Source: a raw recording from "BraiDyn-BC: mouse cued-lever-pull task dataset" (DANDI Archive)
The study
25 water-restricted, head-fixed mice were trained over 15 sessions to pull a lever with the right forelimb within 1 s of a tone and hold it for a water drop, while the dorsal cortex was imaged. The collection was made to relate cortex-wide activity to movement and to behavioural change during learning.

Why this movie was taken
It is one of many recordings, not chosen for what it shows: training day 3, awake female VGluT1-Cre::Ai162 mouse, 158 days old. GCaMP6s in excitatory neurons reports population calcium through the intact skull, not single cells. Olfactory bulbs are at top, visual cortex at bottom, left hemisphere on the left. Left panel: blue-excited fluorescence, fixed contrast. Right panel: blue minus violet dF/F against each pixel's 25th percentile in the clip, -5.2% (black) to +20.9% (white); some blood-flow signal remains on vessels. Each frame averages 9 raw frames, about 0.3 s apart, 0 to 59.4 s, an excerpt of a longer session. Motion-corrected by the authors; no bleaching correction stated. Spatial scale not recorded. Tones at 3.9, 27.9 and 47.2 s, each followed by a successful pull; water at 4.1, 28.1 and 47.6 s. The lever was also pulled at other times, with lick-sensor contacts around most pulls.

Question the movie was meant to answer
Does activity across the dorsal cortex change around tones, lever pulls, licking and water, and if so where and when?

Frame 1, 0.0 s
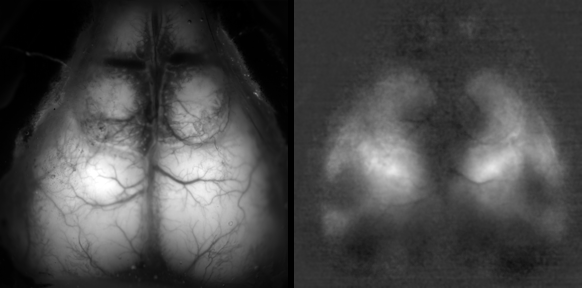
The dorsal cortex is filmed through the intact skull, with frontal and motor areas behind the olfactory bulbs, somatosensory areas further back and to the side, and retrosplenial and visual cortex at the rear. Excitatory neurons carry GCaMP6s, which brightens when spikes and synaptic input let calcium in. Each spot therefore sums many cell bodies and neurites, and the indicator's decay, on the order of a second, smooths fast events. In other mouse work, sound, limb movement, licking and arousal recruit overlapping networks linked by thalamic, callosal and corticocortical axons. The experiment asks how a tone, a right forelimb pull and water engage these areas in an animal still early in training.

The cortex is already active nearly 4 s before the first tone. Calcium is highest in a patch on each hemisphere, probably limb and trunk somatosensory cortex, and extends forward into motor cortex and outward along the lateral cortex. Midline and visual areas stay low, so this is not a uniform brain-wide rise. The near symmetry suggests bilateral sensorimotor drive from spontaneous movement, an uncued pull or licking, though the frame cannot say which. The dark line beside the right patch follows a vessel, where residual blood signal or absorption shapes the apparent edge.

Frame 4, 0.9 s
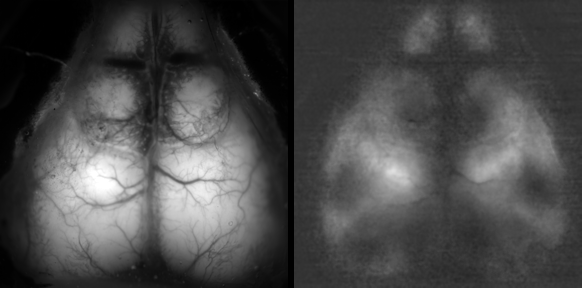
The olfactory bulbs have now joined in, while the sensorimotor response is subsiding. Calcium climbs steadily in both bulbs over about 0.9 s. In VGluT1-Cre mice this signal could come from mitral and tufted cells, the bulb's output neurons, and from glutamatergic feedback axons arriving from olfactory cortex. A bout of sniffing is a plausible cause, because in other awake mice these output neurons follow the sniff rhythm even without an odour (PMC7378796). Breathing is not recorded here, and residual blood signal could contribute.

Frontal and somatosensory cortex hold their level through the uncued pull and lick contacts recorded at 0.2 to 0.6 s, then dim together by 0.9 s. The right somatosensory patch loses about a quarter of its signal and the left about an eighth. This fits a movement-linked drive that weakens as the pull ends, with the fall slowed by calcium clearance and GCaMP6s unbinding. Visual cortex becomes slightly less dark, so activity is shifting between areas rather than falling everywhere, perhaps with a change in arousal. All this precedes the first tone, so the cue did not cause it.

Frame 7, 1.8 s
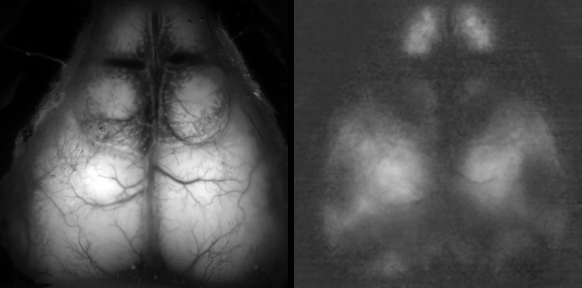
Activity is withdrawing from frontal and lateral motor cortex while the somatosensory patches persist, so the early sensorimotor response is separating into parts with different time courses. By 1.8 s frontal cortex has fallen from about 5% to little over 1%, apart from a faint spot on each side of the midline. The somatosensory patches instead dip and regrow, becoming broadest at 1.5 s as they round off and extend backward, while the left one's sharp peak softens. Continuing feedback from the limbs or trunk after the pull, perhaps during a posture change, could maintain them, with local and callosal connections helping the spread; slow GCaMP6s decay alone would not explain growth at the edges.

The olfactory bulbs peak at 1.5 s, near 8%, and are already declining by 1.8 s, about a second after the pull ended. A brief sniffing bout remains plausible. A small patch in left visual cortex also brightens slightly. The first tone is still about 2 s away.

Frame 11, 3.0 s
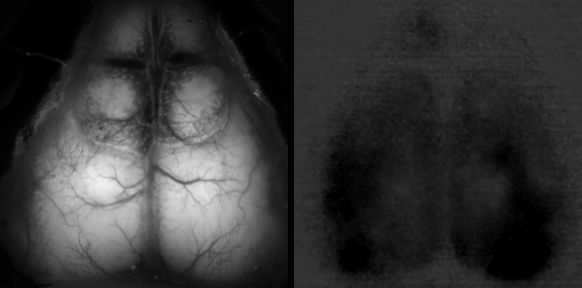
The cortex is falling into a widespread low-activity state, ending the early sensorimotor episode about 0.9 s before the first tone. The somatosensory patches shrink toward their centres and are almost gone by 3.0 s. The olfactory bulbs, declining since 1.5 s, lose more than half of what remains between 2.1 and 2.4 s and reach baseline or below by 3.0 s, so any sniffing bout probably ended here.

Decline is not simultaneous: right posterolateral visual cortex drops well below baseline first, by 2.4 s, while the left visual patch persists, then left lateral and posterior cortex follow. Because the baseline includes ongoing activity, falling below it could mean that excitatory neurons are firing less than usual, with GCaMP6s releasing calcium as input fades. The mouse is also moving less, with the load sensor averaging about a third of its session mean from 2 to 4 s, so loss of movement drive, a synchronised pause or a drop in arousal might explain it. Alternatively, increased blood volume after the movement could absorb light and be incompletely subtracted, exaggerating the dip, especially at the back.

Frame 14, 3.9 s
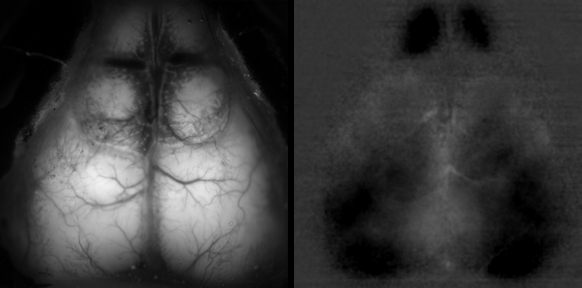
The low state is breaking up, with anterior cortex recovering before the tone and medial cortex rising around it. By 3.6 s excitatory activity has risen modestly in a band along frontal and anterolateral cortex on both sides, perhaps as preparatory movement or rising arousal. This part cannot be a tone response.

At 3.9 s calcium rises more abruptly along the midline, broadest over retrosplenial cortex. This frame averages about 0.3 s and may span the tone and the start of the pull, so sound, movement and arousal cannot be separated. The sinus and a branching vessel brighten too, so blood-flow residue or slight brain motion contributes, though the diffuse retrosplenial rise extends beyond the vessels.

The olfactory bulbs swing the other way, falling well below baseline mostly between 3.3 and 3.6 s, probably from reduced airflow-driven input, blood-volume change, or both. Lateral posterior and visual areas remain low, so any early task response is not yet cortex-wide.

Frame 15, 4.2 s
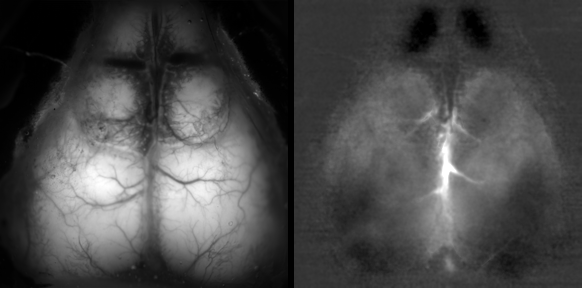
Excitatory activity is now rising across much of both hemispheres as the mouse pulls and earns water. Frontal motor cortex and lateral somatosensory cortex recover broadly within about 0.3 s, while posterolateral and visual areas climb out of their trough but remain lowest. The rise is nearly symmetric rather than confined to the left hemisphere that controls the right forelimb, which suggests that arousal, posture or orofacial movement joins the pull; lick contacts began together with it at 4.0 s. Water came at 4.1 s, so tone, pull, licking and reward overlap here. The olfactory bulbs stay low, so this is not a uniform shift.

The strongest change is vascular: the sagittal sinus and its tributary veins brighten sharply. Blood carries no GCaMP, and a neurally driven blood-flow response usually builds more slowly, so a movement-linked pressure change or brain shift, imperfectly subtracted, is more likely. Much of the narrow midline rise at 3.9 s was probably the start of this. The diffuse retrosplenial signal also strengthens, more than doubling from 3.9 s, but it grades smoothly away from the sinus, so scattered vascular signal may add to real activity.

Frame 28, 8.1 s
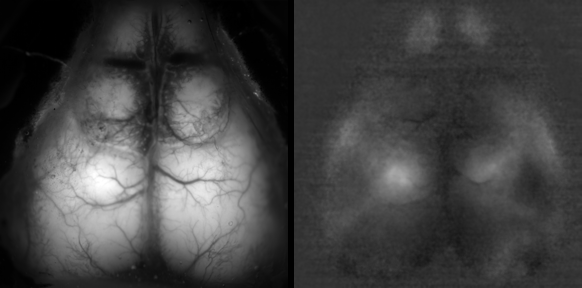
The task-period response spreads through bilateral sensorimotor cortex, then contracts to the somatosensory patches. Frontal, lateral and somatosensory areas climb to a broad high by 5.4 to 5.7 s, over a second after water, with a brief posterior rise at 5.7 s. Slow GCaMP6s explains some lag, but the lever stayed pulled until 6.8 s and lick contacts lasted until 7.3 s, so continuing limb and mouth movement probably sustains the high. Frontal cortex withdraws mostly between 7.2 and 8.1 s, as these contacts end, while the left patch sharpens to a peak near 7.5 s before fading. Frontal cortex also withdrew first before the tone, so the order probably reflects movement and bodily feedback more than the cue. The stronger left patch fits right-limb feedback, but its exact body area is uncertain.

The olfactory bulbs recover from their trough to above baseline, possibly with renewed sniffing. The sinus signal collapses between 4.8 and 5.1 s, then returns weakly in steps. Such jumps fit movement-linked pressure, blood-volume or brain-position changes better than a slow flow response; clear motion at 6.0 s outlines vessels and skin together.

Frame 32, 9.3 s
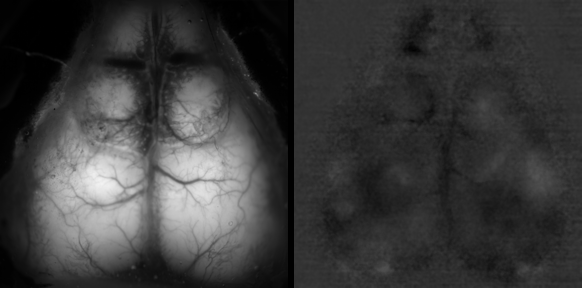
The sensorimotor episode is ending, and the cortex returns to a low state much like the one before the first tone. Calcium in the left somatosensory patch falls by more than half within about 0.6 s, then more slowly, as expected if excitatory drive stops and the remaining signal reflects calcium clearance and GCaMP6s unbinding. The right patch, weaker at the start, leaves a faint oblique band. Lateral cortex and the olfactory bulbs lose most of their signal sooner, by 8.4 s, and the bulbs drop below baseline by 9.3 s. Right posterior visual cortex bottoms out near 8.7 s and then partly recovers.

The low state is not uniform. From 9.0 s, weak activity appears in right frontal cortex and strengthens in a right lateral area that was among the darkest at 8.1 s. If the lateral area is whisker cortex, this pairing could reflect whisking and its sensory feedback, but whiskers are not shown. No tone occurred here, so these are not cue responses.

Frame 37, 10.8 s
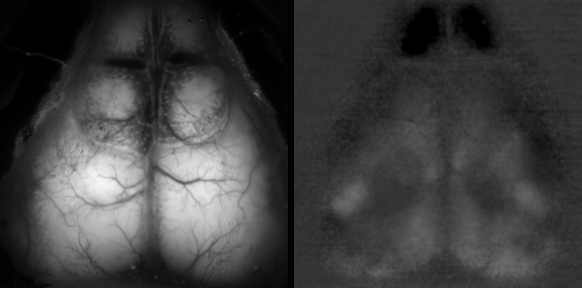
The cortex is leaving its low state by a different route, with medial and posterior networks recovering while the limb and trunk somatosensory patches stay quiet. Excitatory activity rises in paired strips flanking the rear midline, probably retrosplenial and medial visual cortex, mostly between 9.3 and 9.9 s, then holds. The sinus between them stays dark, unlike in the task-period vascular surge, so a neural source is more likely. In other mouse work, such areas are often active together during quiet wakefulness. That fits the record here: no lever or lick contact since 7.3 s, and the lowest body movement of the clip from 8 to 10 s.

A left patch lateral to and behind the limb area, probably whisker barrel cortex, strengthens by 9.9 s and persists; its right counterpart is faint at 10.5 s and clear only by 10.8 s. Staggered whisker input or callosal coupling could explain this delay, though whiskers are not shown. The earlier right lateral patch, slightly farther forward, fades by 9.9 s.

The olfactory bulbs fall far below baseline by about 10.2 s and stay there. With no tone nearby, reduced sniffing or a blood-volume change fits better than a cue response.

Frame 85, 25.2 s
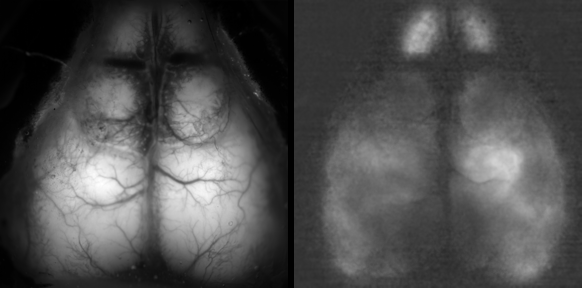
The cortex runs through a series of movement-linked surges, all without a tone. Uncued pulls with lick contacts began at 10.9, 15.1, 19.0 and 23.6 s, and each time frontal, lateral and somatosensory cortex rose on both sides within about 0.3 s. Movement, or the arousal that accompanies it, is therefore enough to start the sequence.

The first surge differs. After that pull ended at 11.8 s, calcium jumped across visual and retrosplenial cortex, passing 20% on the right by 12.3 s and staying high past 13.5 s while lateral frontal cortex fell below baseline. This was the strongest and most posterior event so far, and no recorded pull or lick accompanied its rise. Visual input, stronger on the left side of the body, or a spontaneous change of state could explain it.

Visual cortex was again darkest near 23.4 s. The sinus and its veins brightened at 23.7 s with the pull and had faded by 24.3 s. Frontal and left somatosensory cortex then dimmed while the right patch became the cortical peak by 24.9 s, so the earlier left bias is not a fixed right-limb signature. The olfactory bulbs lagged, rising mostly after 24.6 s, probably with renewed sniffing.

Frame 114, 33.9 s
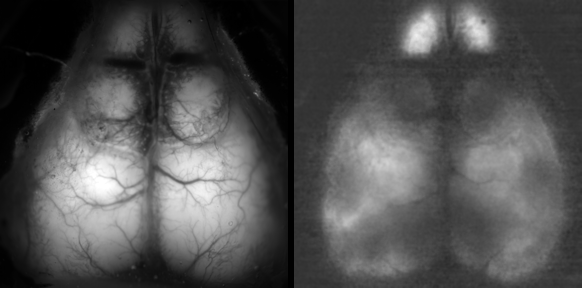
The second tone and pull, both at 27.9 s, restart the sensorimotor sequence, which lasts as long as the mouse holds the lever. Frontal and lateral cortex rise together in the 27.9 s frame and peak by 28.5 to 28.8 s, with the sinus and veins brightening too; the somatosensory patches peak slightly later. By 30.9 s two foci stand out in left somatosensory cortex, which reaches over 15% against about 9% on the right. This bias fits feedback from the right forelimb on the lever, with the second focus perhaps another body part.

The olfactory bulbs and visual cortex rise sharply together between 31.5 and 31.8 s, just before the lever is released at 32.1 s and licking stops. Frontal cortex then withdraws, while the somatosensory patches persist, revived during a brief pull with a lick at 32.9 s. By 33.9 s the bulbs are brightest and a left posterolateral band stands out, perhaps as licking gives way to sniffing. Frontal withdrawal comes later than after the first tone, as the longer pull predicts, so it follows ongoing behaviour rather than a fixed cue clock.

The sinus brightens again at 33.0 s with the brief pull, favouring a movement-linked vascular or residual motion signal.

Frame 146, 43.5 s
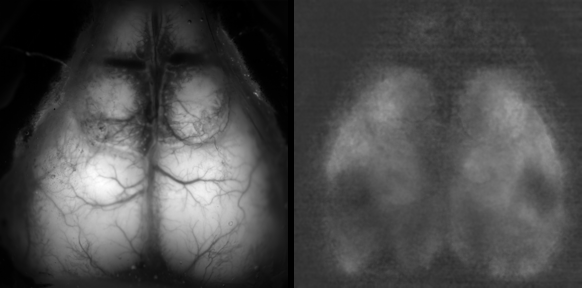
The cortex now runs through three surges with no tone, at recorded pulls beginning at 36.0, 39.9 and 42.8 s, each with lick contacts. The last two lie about 3 s apart, so the sensorimotor sequence can restart quickly whenever the mouse moves. The 36 s surge was modest, about 9% in both somatosensory patches.

In the low states before the first two pulls, at 35.1 and 39.6 s, the right somatosensory patch was the deepest part of cortex. By 40.2 s frontal and lateral cortex had recovered on both sides, and by 41.1 s that patch was the cortical peak, as expected if bodily feedback follows the movement. Frontal cortex withdrew first again, and posterior cortex sank below baseline by 42.6 s.

Paired medial frontal spots, probably motor cortex, rise in the 42.6 s frame, which overlaps the start of the third pull, and may reflect movement preparation or onset; no clear pair preceded the second. By 43.5 s activity is strongest frontally and laterally, with the somatosensory patches only modest.

The sinus brightens at each onset, again fitting a movement-linked signal. The olfactory bulbs are bright while cortex is low at 39.6 s, but near baseline at 43.5 s, so they do not simply mirror cortex.

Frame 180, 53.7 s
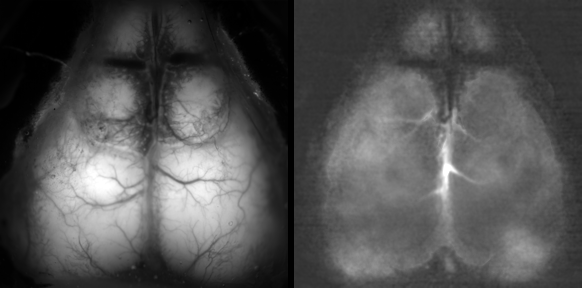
The cortex passes through an uncued whole-cortex surge and the third rewarded pull, then restarts with another uncued pull. At 44.1 to 44.4 s, after lever and lick contacts had stopped, calcium jumped almost everywhere and lateral cortex reached its highest level of the clip so far. Right medial frontal and visual areas joined strongly, perhaps with body movement, which averaged twice the session mean from 44 to 46 s.

The third tone, at 47.2 s, is the only one clearly ahead of its pull, at 47.6 s. Sensorimotor cortex barely changes by the 47.4 s frame, apart from a faint midline and sinus rise, then climbs on both sides at 47.7 s. The broad response therefore follows the pull more closely than the sound. Both somatosensory patches and lateral frontal cortex stay high until the lever is released at 50.0 s. Frontal cortex then withdraws, mostly by 51.3 s, and the right patch becomes the deepest trough by 53.1 s, while paired visual patches persist.

The olfactory bulbs climb until 52.8 s, opposite to most of cortex, which argues against a uniform blood or illumination shift and fits strong sniffing; they fall before the next pull. Medial frontal strips rise at 52.5 to 52.8 s but weaken by 53.1 s. The sinus brightens sharply with the pull at 53.4 s, as frontal and lateral cortex recover.

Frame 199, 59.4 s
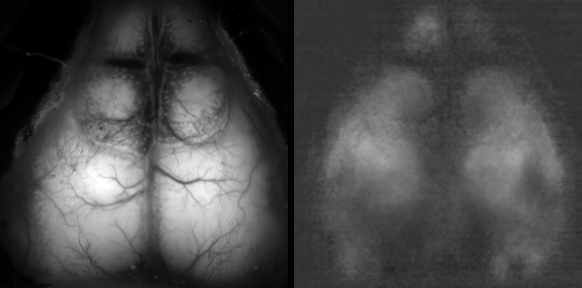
The cortex completes another sensorimotor cycle and starts the next about 5 s later, with no tone in this interval; each began with a recorded pull and lick contacts, at 53.4 and 58.5 s. Calcium moves from the broad recovery into both somatosensory patches, which peak near 55 s as the first pull ends. Frontal cortex withdraws by 56.1 s, and the right patch outlasts the left. The trough then shifts forward: visual cortex is darkest at 57.6 s and the somatosensory patches at 57.9 to 58.2 s, perhaps as excitatory drive or blood volume changes at different times. Frontal and lateral cortex recover by 58.5 s while the patch centres are still dark, and the patches catch up by 59.4 s, as expected if bodily feedback follows motor drive.

The olfactory bulbs stay high as frontal cortex falls, then drop in two steps, at 57.3 s and around the pull at 58.5 s.

The sinus jumps with the second pull, to about 12%. Before it, from 55.8 s, the sinus stays faintly raised and stands out mainly because the surrounding cortex darkens, so a slower blood-volume signal probably adds to the movement-linked one. Repeated uncued cycles show that a tone is unnecessary, but movement cannot be separated from arousal here.

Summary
Excitatory neurons across the dorsal cortex sum into a calcium signal that alternated between high and low states about every 3 to 8 s. All twelve surges that began in the clip after the first started within about 0.3 s of a recorded lever pull, three cued and nine uncued. A typical episode began with broad, bilateral frontal and lateral recovery (4.2, 23.7, 53.7 s). Limb and trunk somatosensory patches followed frontal cortex by about 0.3 s and outlasted it (1.8, 8.1, 51.3, 56.1 s). This order could reflect motor drive followed by bodily feedback, with slow GCaMP6s decay smoothing the ends.

Two large events outlasted or followed an uncued pull. Visual and retrosplenial cortex surged at 12.3 to 13.5 s, the strongest signal of the clip, and nearly the whole cortex at 44.1 to 44.4 s. Low states were uneven: medial and posterior cortex recovered separately at 10.8 s during bodily quiet, and visual patches persisted at 53 s. The olfactory bulbs followed their own course, peaking near 33.9 and 52.8 s, probably with sniffing. The sinus brightened at most pull onsets, a movement-linked vascular or motion signal.

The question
Largely yes, for movement. Frontal, lateral and somatosensory cortex rose on both sides around every cued pull, with visual cortex lagging or lower, and stayed high for as long as the lever was held (to 6.8, 32.1 and 50.0 s) and about 1.5 to 2.5 s longer. Uncued pulls produced nearly the same rise over the first second: about 4% to 10% in the somatosensory patches in both cases. So neither tone nor water is needed for the onset. The third tone led its pull by 0.4 s, and the broad rise came with the pull. In another mouse, a missed tone with no pull or lick brought no rise, whereas five missed tones with licks but no pull, in two further mice, did raise somatosensory cortex. In other mouse work, movement likewise drives widespread bilateral cortical activity (PMC8324299). Pull and lick contacts almost coincide here, so limb, mouth, arousal and reward cannot be separated, and frames of 0.3 s cannot show which area led the movement. Three cued trials in one session cannot show learning.

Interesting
1. Somatosensory episodes after rewarded pulls lasted 3.6 to 6.3 s and most uncued ones 1.5 to 3.3 s, but rewarded pulls were also longer. Episode length followed pull length closely (correlation 0.95, eleven episodes), so sustained holding and licking, rather than reward itself, may set it. Compare rewarded and unrewarded pulls matched for duration and lick count.

2. The visual and retrosplenial surge (12.3 s) began after an uncued pull had ended, was stronger on the right, and continued while lateral frontal cortex fell below baseline. A visual input from the left or a spontaneous state change could explain it. The event is certain; its cause is a guess. Record the eyes, whiskers and ambient light, and look for repeats.

3. The left somatosensory patch reached the higher peak in all three rewarded episodes, and the right in seven of eight completed uncued ones, although the task uses the right forelimb. The left lead appeared late in the pull or after it. Long right-forelimb holding may favour the left side, with other limbs or posture dominating short pulls. The numbers are small. Track all four limbs on video and map the patches by touching each limb.

4. The olfactory bulbs rose about a second after cortex, loosely, and sometimes as it fell (39.6, 52.8 s). Sniffing after movement could explain this, but residual blood signal could too. Record nasal airflow, and image a calcium-insensitive fluorophore.

